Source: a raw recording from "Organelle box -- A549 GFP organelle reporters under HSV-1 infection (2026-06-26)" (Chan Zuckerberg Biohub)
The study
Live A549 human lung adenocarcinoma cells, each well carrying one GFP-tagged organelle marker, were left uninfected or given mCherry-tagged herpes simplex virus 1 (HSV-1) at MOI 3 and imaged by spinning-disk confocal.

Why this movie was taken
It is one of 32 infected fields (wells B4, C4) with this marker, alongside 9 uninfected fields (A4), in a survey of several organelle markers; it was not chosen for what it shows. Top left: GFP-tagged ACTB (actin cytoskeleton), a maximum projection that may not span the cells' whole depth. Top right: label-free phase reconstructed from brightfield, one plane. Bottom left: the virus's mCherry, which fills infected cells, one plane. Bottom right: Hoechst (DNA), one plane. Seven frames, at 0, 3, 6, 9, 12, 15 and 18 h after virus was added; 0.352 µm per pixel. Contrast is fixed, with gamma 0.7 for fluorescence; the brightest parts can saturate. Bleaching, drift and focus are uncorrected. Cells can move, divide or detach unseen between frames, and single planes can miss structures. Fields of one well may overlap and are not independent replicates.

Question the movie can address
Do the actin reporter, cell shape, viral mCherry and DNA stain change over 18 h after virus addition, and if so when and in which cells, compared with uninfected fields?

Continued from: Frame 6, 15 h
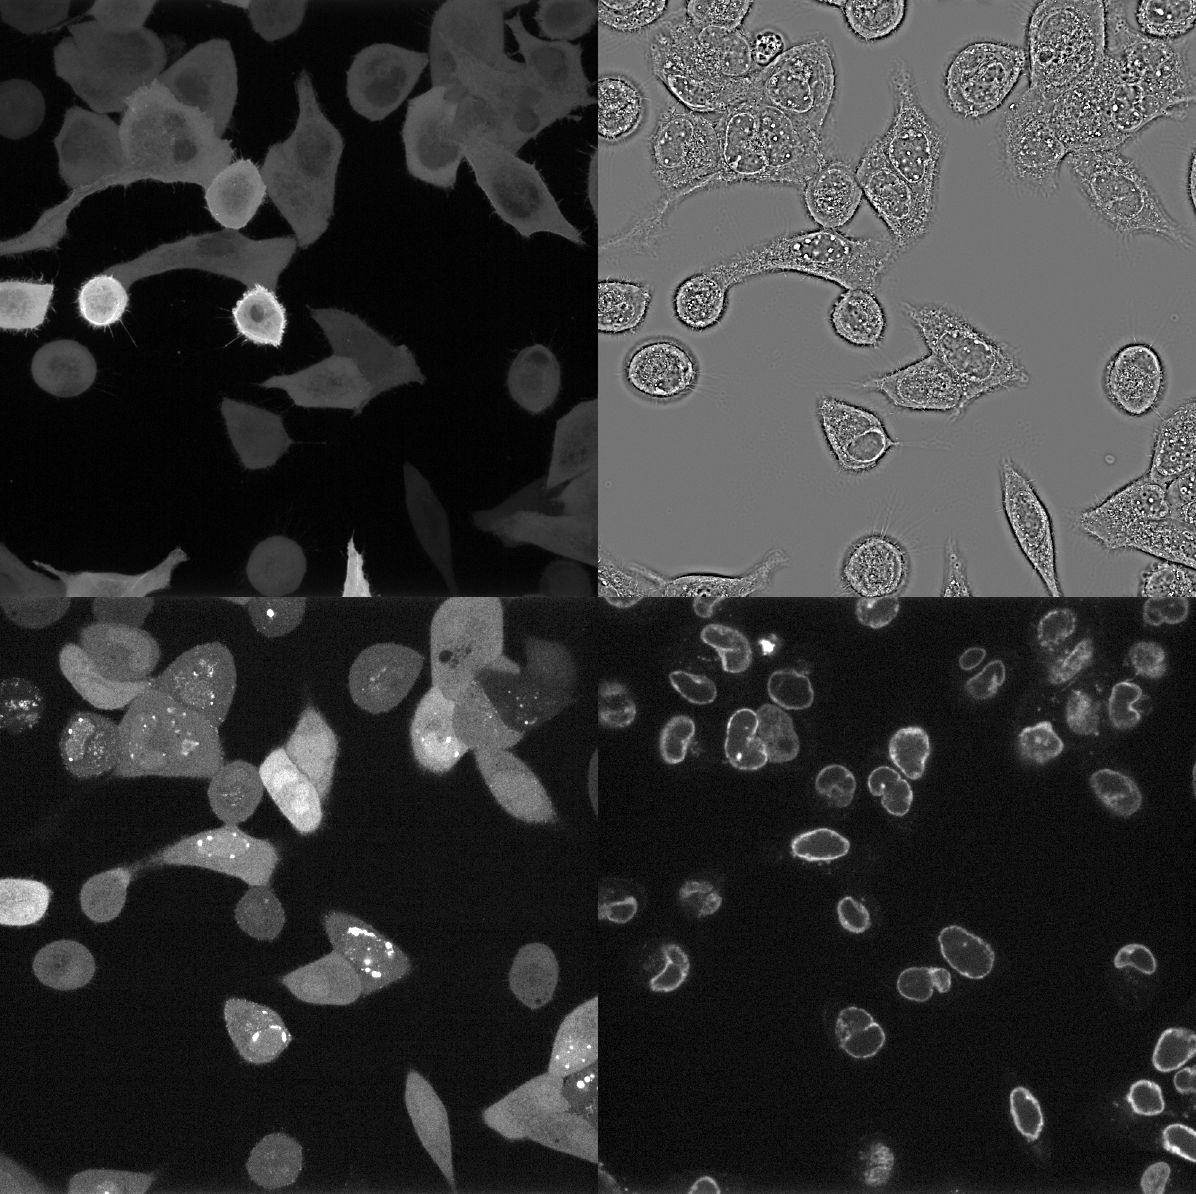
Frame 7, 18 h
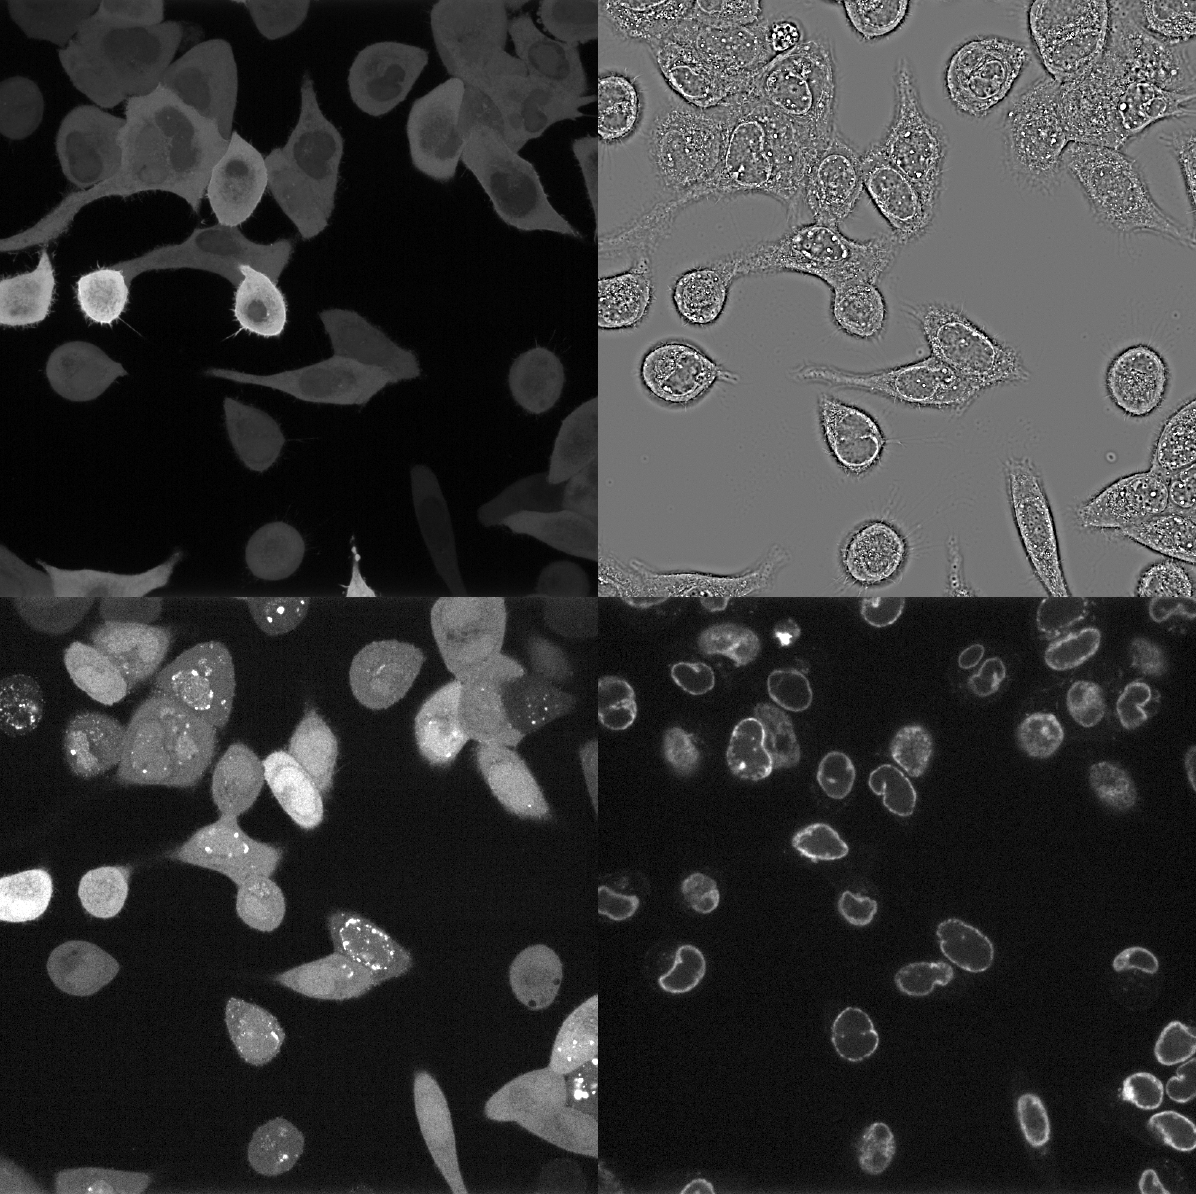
Infection has entered a phase of nuclear accumulation, yet these cells are still not rounding up together. In the triangular cell, mCherry puncta now outline almost the whole nucleus at its Hoechst rim, and a ring has formed in an upper-left cell, suggesting protein gathering at or near the nuclear envelope. Nuclear mCherry has risen to about 1.7 times the surrounding cytoplasm, clearly in the brightest upper-middle cell and several upper-left ones; in the upper-left cells ACTB-GFP is also more sharply excluded from nuclei. Four nuclei followed since 6 h are now 20–50% larger in section. Expanding replication compartments could explain the swelling; in Vero cells HSV-1 also enlarges nuclei at 12–16 h (PMC6832731), though a single plane cannot give volume.

Both crescent-tip cells have brightened further in mCherry. The triangular cell's neighbour has extended a long actin-containing tail, the cell above the crescent has elongated, and the isolated left cell has grown a pointed end. Actin-based shape change thus continues late, so the 15 h retractions were not a general endpoint.

Many Hoechst-bright rims persist; several other nuclei now look speckled, possibly from a shifted focal plane. Uninfected cells at this time are spread over most of the field with rimless nuclei, so the sparse, compact population here is associated with infection.

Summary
HSV-1 delivers its DNA to the nucleus, where viral genes are expressed in sequence while actin, tension and adhesion set the host cell's shape. At 0 h these A549 cells were mostly spread and lacked mCherry. By 3 h many had retracted into spindles or balls, although only one showed faint mCherry. Expression spread to several cells by 6 h and most flat cells by 9 h. Many compact cells turned positive later, at 12–15 h, so infection progressed asynchronously. Several cells respread as mCherry rose, showing that adhesion and protrusion still worked. A few positive cells retracted at 15 h, but others extended tails by 18 h. ACTB-GFP dimmed in some cells and stayed bright in contracted ones. From 6 h chromatin increasingly formed peripheral rims, consistent with replication compartments filling nuclear interiors, and nuclei then enlarged. mCherry puncta appeared inside nuclei by 6 h and gathered at the nuclear margin in some cells by 15–18 h, as diffuse mCherry became enriched over nuclei.

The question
Yes, all four change, compared here with three uninfected fields from one well. mCherry appears first in one cell at 3 h, in most flat cells by 9 h and in nearly all visible cells by 15–18 h; uninfected cells stay dark. Shape changes mainly between 0 and 6 h, before most detectable mCherry: cell cover falls from 58% to 35%, then recovers only to about 40%. Uninfected cells remain mostly spread, some divide, and their cover rises to 83–89%. Two further infected fields also lose cover, although in the other infected well this starts only after 3 h. Median in-cell ACTB-GFP falls 19–25% in three infected fields but 4–12% in uninfected ones, so bleaching is unlikely to explain all of it; shutoff, thinning and shape remain possible. Fringes of beads give way to spikes by 3–6 h, but beads and spikes also occur without virus. Hoechst rims are common by 6 h and sharpen by 9–15 h, while virtually no uninfected nucleus shows one. Rims do not scale with mCherry among cells, and some appear before it. Because cells retract before mCherry is detectable and infected and control wells differ, an effect of the inoculum cannot be excluded for the earliest change.

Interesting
1. Compact cells often turn positive late, and some spread as they do (9–15 h). Rounding may delay infection, or a shared stress may cause both. The pattern is moderately convincing, its cause uncertain. Test by tracking area and mCherry onset across wells, then confining cells on micropatterns before infection.

2. In the triangular cell, mCherry puncta arise inside the nucleus, grow and then outline its margin (6–18 h). Many other positive cells carry puncta, while some, such as the upper-middle pair, stay diffuse. These could be viral protein assemblies or aggregates caused by the tag, as reported when the capsid protein VP26 is badly tagged (PMC3432071); which protein carries mCherry here is unknown. The nuclear position and relocation are clear, their identity is not. Test with lamin and capsid labels, electron microscopy and a second reporter virus.

3. Nuclei enlarge after their rims form: the teardrop cell's grows from about 180 to 270 µm² in section between 6 and 18 h and loses most of its cleft, and three others grow by 20–30%. Expanding replication compartments may inflate the nucleus, or lamina weakening may relax its folds. Confidence is moderate because a single plane cannot give volume, and many other nuclei stay lobed. Test with three-dimensional nuclear imaging, ICP8 staining and viral DNA polymerase inhibition.

